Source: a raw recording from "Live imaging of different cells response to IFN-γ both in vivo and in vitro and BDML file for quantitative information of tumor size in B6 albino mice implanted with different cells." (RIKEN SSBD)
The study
Mouse tumour lines carry an interferon sensing probe. Here IFN-γ-responsive GAS elements drive an mCherry-Akaluc fusion; only its luciferase light is shown. Subcutaneous tumours were imaged in living B6 albino mice.

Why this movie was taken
It is one session of a series following implanted BrafV600E melanoma cells over successive days, here day 5, to compare reporter light between cell genotypes. Movies of one cohort are not independent replicates; the record has another day-5 movie, and how the two cohorts relate is not stated. Per the file note, the upper row has parental (left) and Gnaq-/- (right) cells, the lower row Ifngr1-/- (IFN-γ receptor knockout, left) and Gnaq-/- Ifngr1-/- (right). Sides are inferred, probably three positions each; the hosts are not knockouts. Left panel: lit reference image, which can also show strong luminescence. Right: luminescence of the same field, black-red-yellow-white, square-root scale, baseline-subtracted, lightly smoothed, fixed contrast. 109 frames, 30 s apart, 0 to 54.0 min; nominally 500 µm per pixel (unverified). Frames 11-18 are black filler for a pause (4.5 to 8.9 min), when AkaLumine-HCl was probably injected intraperitoneally. Changes within the session mainly reflect substrate supply, not new transcription; brightness also depends on tumour size and depth.

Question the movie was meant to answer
How is luminescence distributed across the mice, does it change during the session, and does it differ between positions?

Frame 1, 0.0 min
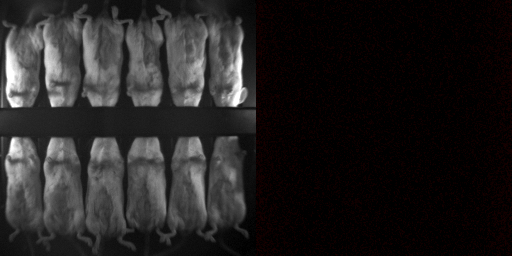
The system is a set of anaesthetised mice carrying BrafV600E melanoma cells that report whether they sense interferon-γ. In other systems, activated T and NK cells release IFN-γ, which binds its receptor on tumour cells. JAK1/2 then phosphorylate STAT1, whose dimers bind GAS elements, here driving mCherry-Akaluc. Akaluc emits red to near-infrared light that passes fairly well through tissue, but only if living cells supply ATP and oxygen and AkaLumine reaches them through the blood.

The genotypes separate two steps. Ifngr1-/- cells should be deaf to IFN-γ, so their light would indicate receptor-independent or leaky expression. Gnaq-/- cells lack Gαq; in other work, Gq signalling promotes tumour release of immunosuppressive PGE2, so its loss might allow more IFN-γ around the tumour. The double knockout tests whether any Gnaq effect needs the tumour's own IFN-γ receptor.

Twelve mice lie in two rows of six, heads toward a central bar, probably the anaesthetic manifold. No flank or back emits above background, and genotypes cannot be told apart. This fits tumours that lack substrate, probably because AkaLumine has not yet been given. The darkness therefore says nothing about how much Akaluc the cells have already made; it is the baseline for what follows.

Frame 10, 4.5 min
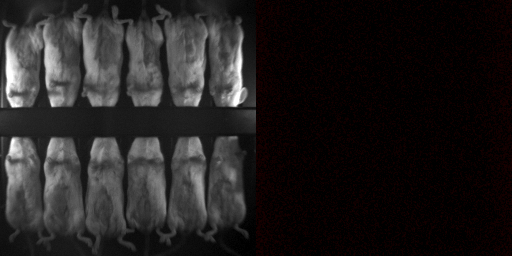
The tumours stay dark through these four and a half minutes in all twelve mice and at every genotype position, and the anaesthetised animals hold their posture. A lone speck over one lower-row mouse at 3.0 min lasts a single frame, so it is probably a cosmic-ray hit on the detector, not tumour light.

A steady zero adds something to the first dark frame. Mouse tissue without substrate gives no detectable glow at this contrast, and any AkaLumine given in earlier sessions of the series has probably been cleared or fallen too low to feed Akaluc. It does not show what AkaLumine would do in tissue lacking Akaluc: in other work the substrate alone produces a weak glow over the liver (PMC7660630). Later light will therefore need to sit at the implants before it is credited to tumour Akaluc. The baseline also cannot separate cells rich in Akaluc but lacking substrate from cells that never switched on the GAS reporter, so it does not yet test IFN-γ sensing or the effect of losing Ifngr1 or Gnaq.

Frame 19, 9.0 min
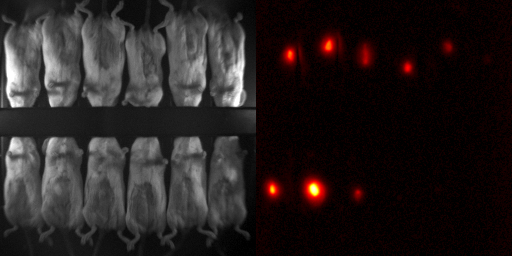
The tumours have begun to emit light because AkaLumine, probably injected during the pause, has reached living melanoma cells that already held Akaluc. Going from darkness to discrete foci on the rear trunk within about 4.5 minutes is too fast for new transcription and translation. It fits substrate entering the blood from the peritoneum, and the slightly shifted bodies fit handling; the onset itself was not filmed.

Light now marks all three parental positions, two Gnaq-/- positions clearly and the third barely. Unexpectedly, the three Ifngr1-/- positions also glow, one brightest of all, while the double-knockout positions are near background. Since both lower-row genotypes lack the receptor, even swapped sides would not explain this light as IFN-γ sensing by the tumour cells. Leaky expression or another STAT1 input, such as type I interferon, is possible, as is a larger or shallower tumour. Uneven substrate arrival may still exaggerate these early differences.

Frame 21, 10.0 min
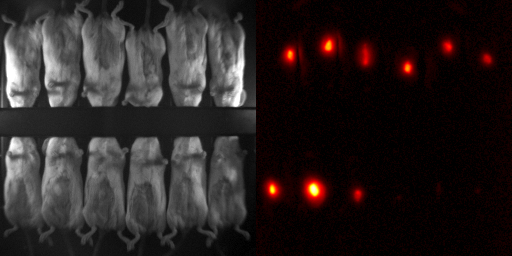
AkaLumine is still reaching nearly every tumour, so light from their existing Akaluc climbs over this minute. The rise is steepest in the Gnaq-/- tumours: the outermost goes from barely detectable to a clear focus in two successive steps, and the other two roughly triple. The third Ifngr1-/- tumour doubles and the parental tumours gain between a third and two thirds. Only the two brightest Ifngr1-/- tumours are near their limit, one up by about a quarter and the other already level.

New reporter transcription and translation could hardly produce such rises within 30 seconds. Staggered delivery fits better: the mice were probably injected one after another along the row, or absorption and tumour perfusion differ. The dim outermost Gnaq-/- tumour at 9.0 min therefore reflected late substrate at least in part, not low IFN-γ sensing.

The double-knockout positions now show only traces just above background. If those mice were also dosed late, their weakness is not yet a genotype effect. The faint streaks beside bright tumours are probably light scattered off neighbouring flanks, not additional reporter-positive cells.

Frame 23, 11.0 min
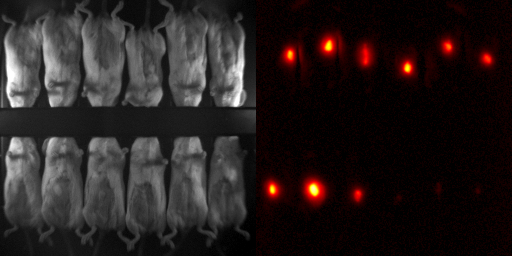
AkaLumine supply still limits the light from most tumours. All three Gnaq-/- tumours brighten again through both 30-second steps, by more than half, and the outermost more than doubles; the innermost now has a core rivalling the brighter parental tumours. The parental tumours also keep rising, by about 15 to 50%, and the third Ifngr1-/- tumour by half. By contrast, one bright Ifngr1-/- tumour is level and the brightest has begun to fall, by about an eighth. Its first flush of substrate may already be redistributing, or local ATP or oxygen may be running down. Ranking parental against Gnaq-/- cells is premature while both still climb.

The double-knockout positions now each show a faint focus on the trunk, slightly clearer than a minute ago. These are probably living tumour cells with a little working Akaluc, which makes a complete absence of reporter or substrate less likely. Low expression, small or deep tumours, or late dosing could all keep them dim. The streak beside the innermost Gnaq-/- tumour strengthens as that tumour brightens, supporting scattered light rather than separate reporter-positive cells.

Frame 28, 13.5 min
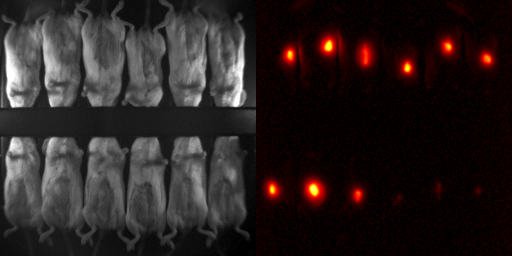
AkaLumine is still accumulating in most tumours, but the mice are no longer in step. Over these 2.5 minutes the two outer Gnaq-/- tumours gain about 60 to 80%, more slowly than in their earlier 30-second jumps, while the innermost pauses. The parental tumours rise by about 15 to 45% and the third Ifngr1-/- tumour by half. The brightest Ifngr1-/- tumour drops by a further tenth and its bright neighbour slips slightly. Enzyme near saturation could flatten a curve, since AkaLumine saturates Akaluc cells at low concentration in culture (PMC8803776), but a fall needs less substrate, ATP or oxygen, or inhibition of the enzyme. Light therefore does not yet track the amount of active Akaluc.

The double-knockout foci roughly double, yet stay at least tenfold weaker than every other tumour. Late dosing may still hold them back, but so large a gap more probably reflects few living cells, little Akaluc, poor perfusion or deep tumours. Receptor loss alone does not explain it, because Ifngr1-/- tumours are bright.

One parental tumour keeps an elongated shape along the body axis, perhaps because cells spread along the injection track, although fur or skin could shape the escaping light.

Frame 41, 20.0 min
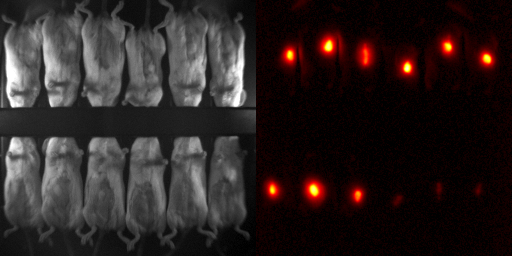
The Gnaq-/- tumours are still gaining working substrate. Over these 6.5 minutes the innermost resumes its climb and gains about two thirds, the middle one about half, and the outermost nearly doubles and catches the other two. The parental tumours rise by about a fifth, the third Ifngr1-/- tumour by more than half. The other two Ifngr1-/- tumours behave differently: one ends level and the brightest slightly lower, each after a small hump near 16 to 17 min. A smooth rise fits AkaLumine still entering from the peritoneum faster than it is cleared, probably after later dosing in the Gnaq-/- group. New Akaluc synthesis is unlikely to add much in so short a time.

Gnaq-/- and parental light now overlap, so peak brightness shows no clear advantage from losing Gαq at day 5, although neither tumour size nor depth is known.

The double-knockout foci also strengthen, one of them more than twofold. They contain living cells with some active Akaluc, yet remain more than tenfold weaker, a gap the square-root display understates. Slow delivery alone now explains this poorly; a smaller surviving cell mass or lower receptor-independent expression is more plausible.

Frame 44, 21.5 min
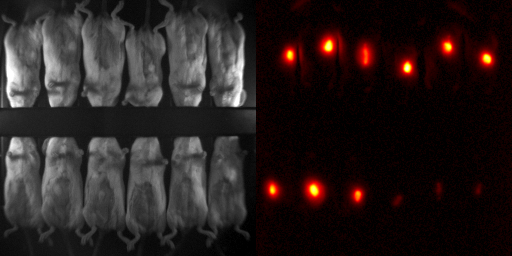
AkaLumine supply is close to its high point in most mice, but the tumours are moving apart. Over these 90 seconds the innermost and outermost Gnaq-/- tumours gain about 6 to 8% and one double-knockout focus about a tenth, while the brightest Ifngr1-/- tumour loses about 6%. The parental tumours change by no more than about 3%. Opposite changes in one field rule out a drift of the detector and point to each mouse's own substrate supply. The Gnaq-/- rise seen up to 20 minutes is therefore slowing but not over, and in one Ifngr1-/- mouse clearance, or a falling supply of ATP or oxygen, already outpaces absorption.

The order among positions holds: parental, Gnaq-/- and Ifngr1-/- tumours stay bright, and the double-knockout foci stay faint. Levelling off does not prove that every tumour receives equal substrate, because a poorly perfused tumour can also settle at a low level. The double-knockout weakness thus remains without an established cause.

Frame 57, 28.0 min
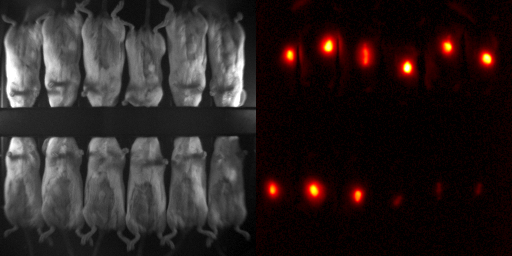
The mice have split into two phases of AkaLumine supply. Over these 6.5 minutes the innermost and outermost Gnaq-/- tumours gain a further 20 to 25% and one double-knockout focus about a third, so substrate is still building up there. The two initially brightest Ifngr1-/- tumours lose about a fifth to a quarter of their light, so substrate clearance or falling ATP or oxygen now governs them. The parental tumours, the middle Gnaq-/- and the third Ifngr1-/- tumour stay within about 7%, near the top of their curves. Early brightening paired with early fading fits earlier dosing or faster absorption in those two Ifngr1-/- mice.

Timing alone does not explain their brightness, because even after fading they remain within the parental range, and the third, later Ifngr1-/- tumour is bright too. Their light more probably reflects substantial Akaluc made without tumour IFN-γ sensing, through leaky GAS activity or another STAT1 input, although a large or shallow cell mass could amplify it. The double-knockout foci remain far weaker. Their light cannot tell us whether they contain fewer living cells, less Akaluc per cell or poorly perfused tissue.

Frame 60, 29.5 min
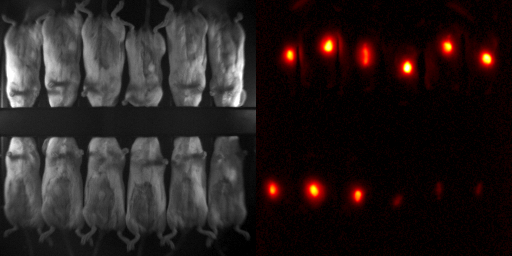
AkaLumine supply is turning over: the Gnaq-/- tumours have stopped rising and stay within about 1% over these 90 seconds, while the two initially brightest Ifngr1-/- tumours each lose a further 5%. Two parental tumours slip by 2 to 3%, and the double-knockout foci show no change beyond their noise. The mice hold their posture, consistent with stable anaesthesia, so the losses probably come from falling substrate more than from movement.

The persisting order limits what the reporter can say about parental cells too. Because Ifngr1-/- tumours shine within the same range without the receptor, parental and Gnaq-/- brightness cannot by itself be read as IFN-γ sensing. Some of that light may come from the same receptor-independent or leaky expression. Separating an IFN-γ-driven part would need light per living tumour cell, or the change across days, which this session does not show.

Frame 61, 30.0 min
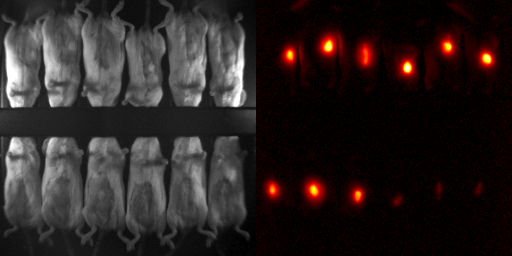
The tumours barely change over these 30 seconds. The parental, Gnaq-/- and two of the Ifngr1-/- tumours stay within about 1%, and the faint double-knockout foci within their noise; only the initially brightest Ifngr1-/- tumour loses about 3%, continuing its fall. The mice also hold their posture, so anaesthesia appears undisturbed.

The tumours have now glowed for at least 21 minutes, but at different points of the substrate curve. The Gnaq-/- tumours are at or just past their maximum, the parental tumours near theirs, and the two early Ifngr1-/- tumours well below theirs, one at less than half. If Akaluc there were saturated, falling AkaLumine would not yet dim it, so those cells are probably working below saturation, unless ATP or oxygen is failing. A single time point therefore catches some tumours at full light and others in decline. Each tumour's own maximum is the fairer comparison, and even that cannot be read as IFN-γ sensing per cell.

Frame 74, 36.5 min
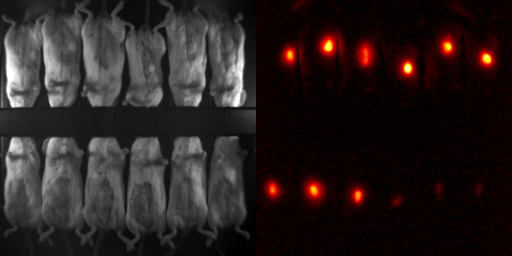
The balance now tips from AkaLumine absorption to loss in most mice. Between 30.0 and 36.5 minutes the initially brightest Ifngr1-/- tumour loses about a fifth of its light, its bright neighbour and one parental tumour about 15%, and the innermost and outermost Gnaq-/- tumours about a tenth. The elongated parental tumour and the middle Gnaq-/- tumour lose only 2 to 3%. One double-knockout focus alone still gains, and the other two slip. Staggered declines fit clearance overtaking absorption at a different time in each mouse; a slow drop in perfusion or oxygen under anaesthesia could contribute.

The Gnaq-/- tumours, late to rise, are also later to fall than the two early Ifngr1-/- tumours, which supports late substrate arrival as the cause of their slow climb. The elongated parental tumour also shows why peak brightness is a poor measure of reporter: its light is spread along the body axis, so a lower peak need not mean less total Akaluc.

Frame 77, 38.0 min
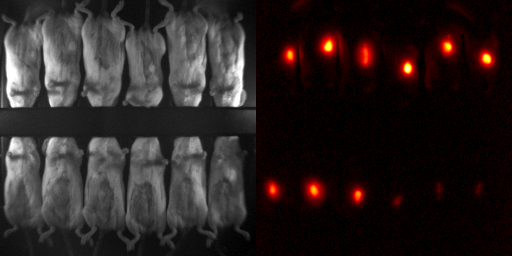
AkaLumine loss continues to outpace supply, slowly enough that each frame looks like the last. Over these 90 seconds every bright tumour slips: the parental and Gnaq-/- tumours by about 2 to 4%, the two initially brightest Ifngr1-/- tumours by 4 to 7%. The double-knockout foci seem to lose about 5% too, close to their noise. The mice keep their posture.

A decline shared by all positions fits a falling blood level of substrate better than an accident in one animal. A sudden loss of perfusion or oxygen in any one mouse is unlikely, because that would probably dim its tumour alone. The steeper loss in the two Ifngr1-/- tumours that lit up first fits mice further along the same clearance curve. The gap between Ifngr1-/- and double-knockout tumours persists, still without a cause that this session can identify.

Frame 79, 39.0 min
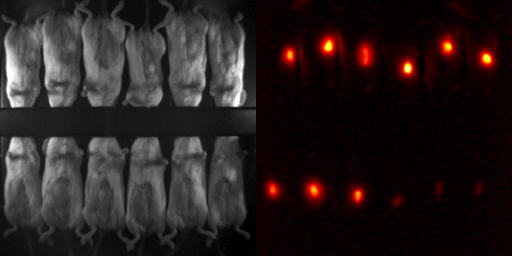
The tumours keep fading slowly as AkaLumine supply falls behind clearance. Over this minute most bright foci lose about 1 to 4%, which is hard to see by eye but shared by parental, Gnaq-/- and Ifngr1-/- positions. The third Ifngr1-/- tumour fluctuates by a few per cent, and the double-knockout foci stay faint without a change beyond their noise.

The spread within each genotype is informative even so. The three parental tumours differ from one another about as much as they differ from the Gnaq-/- tumours, probably because implanted cells survived, spread or lie at depth differently in each mouse. A modest effect of Gαq loss on the GAS reporter could be hidden in that variation, or in the different stages of substrate supply. The double-knockout tumours stand apart because all three are weak, which makes one failed implant or one missed injection an unlikely explanation.

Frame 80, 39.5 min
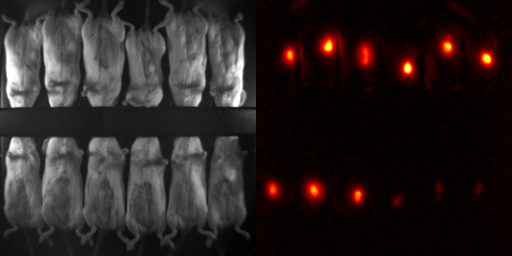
The tumours change too little to see over these 30 seconds. Bright parental, Gnaq-/- and Ifngr1-/- foci differ by no more than about 2%, all in the downward direction expected from the ongoing loss of AkaLumine, and the double-knockout foci stay faint. The mice also keep their posture, so anaesthesia appears undisturbed.

The shared weakness of the three double-knockout tumours needs one more caution. If all three came from one cell line and one preparation, as is likely, they also share any difference in reporter copy number, insertion site or viability at implantation. Such a difference could dim all three without any interaction between Gαq and the IFN-γ receptor, and could equally make the Ifngr1-/- line bright. Agreement among mice argues against an accident in one animal, but does not establish a genotype effect.

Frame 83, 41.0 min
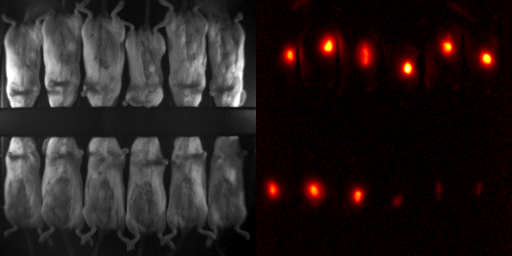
AkaLumine loss goes on dimming the tumours gradually. Over these 90 seconds most bright foci lose about 1 to 4%, the initially brightest Ifngr1-/- tumour about 7%, while the double-knockout foci stay faint and the animals keep their posture.

The long exposure to substrate also shows where reporter-active cells are. Each mouse has one main focus on the rear trunk, and no separate focus has appeared elsewhere after more than half an hour with substrate, which fits melanoma cells still confined to their implants at day 5. Small or deep deposits could escape detection, as could spread cells with the GAS reporter off, so this does not exclude dissemination. The faint streaks on neighbouring flanks remain better explained by scattered tumour light, since the clearest one rises and falls with the tumour beside it.

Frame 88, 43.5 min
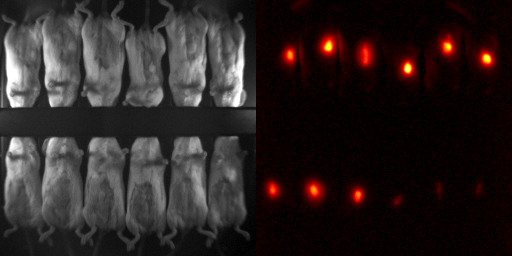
AkaLumine supply keeps falling behind clearance, and light from every genotype slips further. Over these 2.5 minutes the parental tumours lose about 3 to 5%, the Ifngr1-/- tumours about 5 to 10%, and the innermost and outermost Gnaq-/- tumours 9 and 6%; only the middle Gnaq-/- tumour holds. The double-knockout foci stay faint and the animals keep their posture. In other work AkaLumine has a serum half-life of about 40 minutes after intraperitoneal injection (PMC4911627), so a gradual fade at this stage is expected.

Fading does not report on the reporter gene. In other systems, IFN-γ-induced transcription and reporter build-up take hours, and a stable fusion protein would probably blur shorter bursts of signalling. The light therefore probably reflects GAS activity accumulated before the session, by whatever route, scaled by the substrate of the moment. It cannot show whether any tumour is currently receiving more or less IFN-γ than before.

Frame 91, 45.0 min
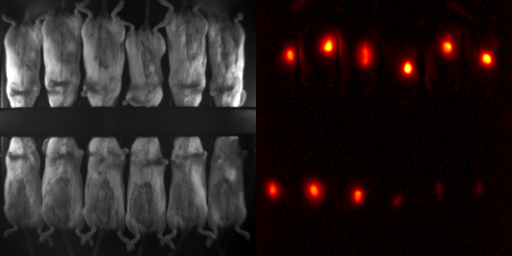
Falling AkaLumine continues to dim the tumours, by about 2 to 3% in the parental positions and about 6% in two Gnaq-/- tumours and the initially brightest Ifngr1-/- tumour over these 90 seconds. The double-knockout foci stay faint, and the animals keep their posture.

The order differs from the first one after substrate arrived. The Ifngr1-/- tumour that led at 9.0 minutes now has a less intense core than the innermost Gnaq-/- tumour. It has lost about 70% of its own maximum, so its fall in rank reflects substrate supply, not less Akaluc; at its height it gave more light than any other tumour so far. The Gnaq-/- cores are now all strong, whereas parental cores vary more, which could hint at more reporter activity without Gαq. Later substrate in the Gnaq-/- mice would produce the same picture at this time, and with three mice per position and unknown tumour size and depth it is only a possibility. Ifngr1-/- light still prevents reading it as IFN-γ sensing.

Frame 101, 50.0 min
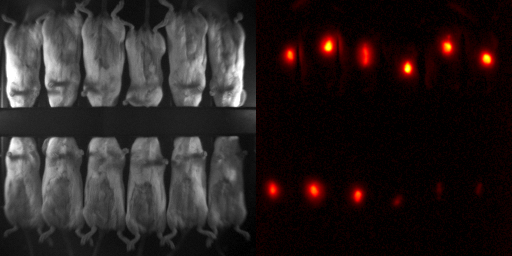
The tumours fade measurably over these five minutes as AkaLumine is cleared faster than it arrives. The innermost Gnaq-/- tumour loses about a fifth of its light, two parental tumours and the outermost Gnaq-/- tumour about a tenth, and the Ifngr1-/- tumours about 10 to 14%. The middle Gnaq-/- tumour loses only about 3%. The double-knockout foci stay faint but detectable, and the animals hold their posture.

The living tumour cells have now emitted light for at least 41 minutes, first limited by substrate arrival and then by its loss. Different rates of fading in neighbouring mice point to each animal's absorption, clearance and tumour perfusion, not to a common change in the camera. For the day series, each tumour's own maximum is therefore a better point of comparison than any fixed time, because maxima have fallen anywhere from about 9.5 to 33 min. This removes much of the timing error, but not differences in living cell number, depth or receptor-independent expression.

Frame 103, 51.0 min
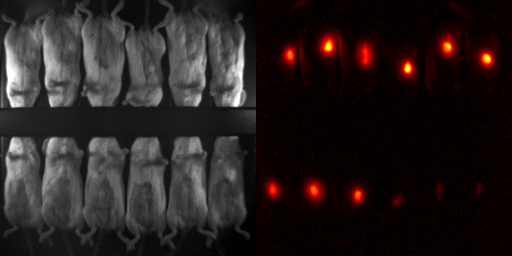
The tumours change little over this minute. Most parental and Gnaq-/- foci stay within about 2%, one Ifngr1-/- tumour loses about 4%, and the double-knockout foci stay faint, so the slow loss of AkaLumine light is too gradual to follow in so short a step. The mice also keep their posture, so anaesthesia appears undisturbed.

The middle Gnaq-/- tumour carries a small, weaker spur on the tailward side of its core. The spur keeps its place and roughly its brightness through the interval, as a fixed group of reporter-active cells would. It is probably a small extension left by the implantation, although fur or a skin fold could also shape the escaping light. Lying so close to the main mass, it is not evidence of dissemination.

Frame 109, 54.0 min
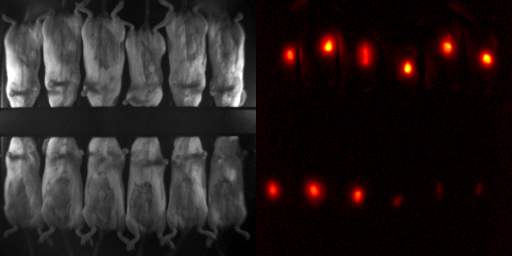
AkaLumine light goes on fading in the session's last three minutes, by about 4 to 8% in most bright tumours, while the innermost Gnaq-/- tumour holds nearly level. The animals keep their posture. The decline shows that Akaluc is not saturated enough to hide falling substrate, unless ATP or oxygen is also dropping.

The melanoma implants therefore went from dark to glowing once substrate probably reached them, rose to a maximum at a different time in each mouse, and then declined, with light confined to one rear-trunk site per mouse. At the end the two Ifngr1-/- tumours that lit up first keep only about 20 and 40% of their maximum, and the others about 50 to 80%. Parental, Gnaq-/- and Ifngr1-/- tumours still end bright, while all three double-knockout tumours end faint, more than tenfold weaker. Light from receptor-null tumours means that these differences do not measure IFN-γ sensing by themselves. Testing that would need living cell number in each tumour, independently made lines, and the change in light across days.

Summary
The melanoma cells carry Akaluc behind GAS elements, so they should make it when IFN-γ activates STAT1. They emit light only when alive and supplied with AkaLumine, ATP and oxygen. All twelve mice were dark from 0 to 4.5 min. By 9.0 min, after the pause when substrate was probably injected, tumours on the rear trunk glowed, too soon for new reporter synthesis.

There was no common plateau. Each tumour rose to its own maximum and then faded: two Ifngr1-/- tumours peaked at about 9.5 and 16.5 min, the parental tumours between about 20 and 26 min, the Gnaq-/- tumours at about 27 to 29 min, and one double-knockout focus only near 33 min. By 54.0 min the two early Ifngr1-/- tumours kept about 20 and 40% of their maximum light and the others about 50 to 80%. Staggered substrate arrival followed by clearance is the likeliest cause; AkaLumine has a serum half-life of about 40 min in other work (PMC4911627). The square-root display makes these changes look small.

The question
The movie answers the descriptive question clearly, but the genotype question only partly. Luminescence comes from one main rear-trunk site per mouse, without a separate distant focus. It changes from absent (0.0 min) to strong (13.5 min), peaks mostly between 20 and 29 min, and then declines (30.0, 41.0 and 54.0 min). Nine tumours at the parental, Gnaq-/- and Ifngr1-/- positions are bright with overlapping levels; the three double-knockout positions are much weaker throughout, more than tenfold even when each tumour is taken at its own maximum. Because receptor-null positions can be bright, light here does not measure IFN-γ sensing alone. Inferred sides, about three mice per position, unequal substrate timing, and unknown tumour size and depth prevent a firm genotype conclusion.

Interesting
1. Ifngr1-/- tumours glow strongly, and one reached the highest light of all twelve. This could mean leaky GAS activity, or STAT1 activation by type I interferon. The light is certain; its cause is not. Either lower-row genotype lacks the receptor, so swapped sides would not remove the puzzle. Test these cells with IFN-γ or IFN-β in culture, block IFNAR in mice, and confirm receptor loss.

2. All three double-knockout tumours are faint beside Ifngr1-/- tumours. The same positions are also the three faintest in the July sessions of days 2 and 6 and, by a smaller margin, in the other day-5 cohort. Gαq might support survival or receptor-independent reporter expression in receptor-null cells, or this line may simply carry less reporter. The difference is secure, the Gαq explanation weak. Test several clones, Gnaq rescue, a constitutive luciferase for cell number, and mCherry per cell.

3. Substrate timing is entangled with genotype position. At 9.0 min the Gnaq-/- and double-knockout tumours had reached a tenth or less of their maximum, most others far more, and two early Ifngr1-/- tumours faded first. Staggered dosing is likely, but perfusion could contribute: the fastest Ifngr1-/- position also peaked first in its row on July days 2 and 6. I am confident of the rise and fall, less of their cause. A fixed-time image would rank the tumours differently at 10 and 45 min, so compare each tumour's maximum, randomise injection order, record dosing times and measure tumour perfusion.

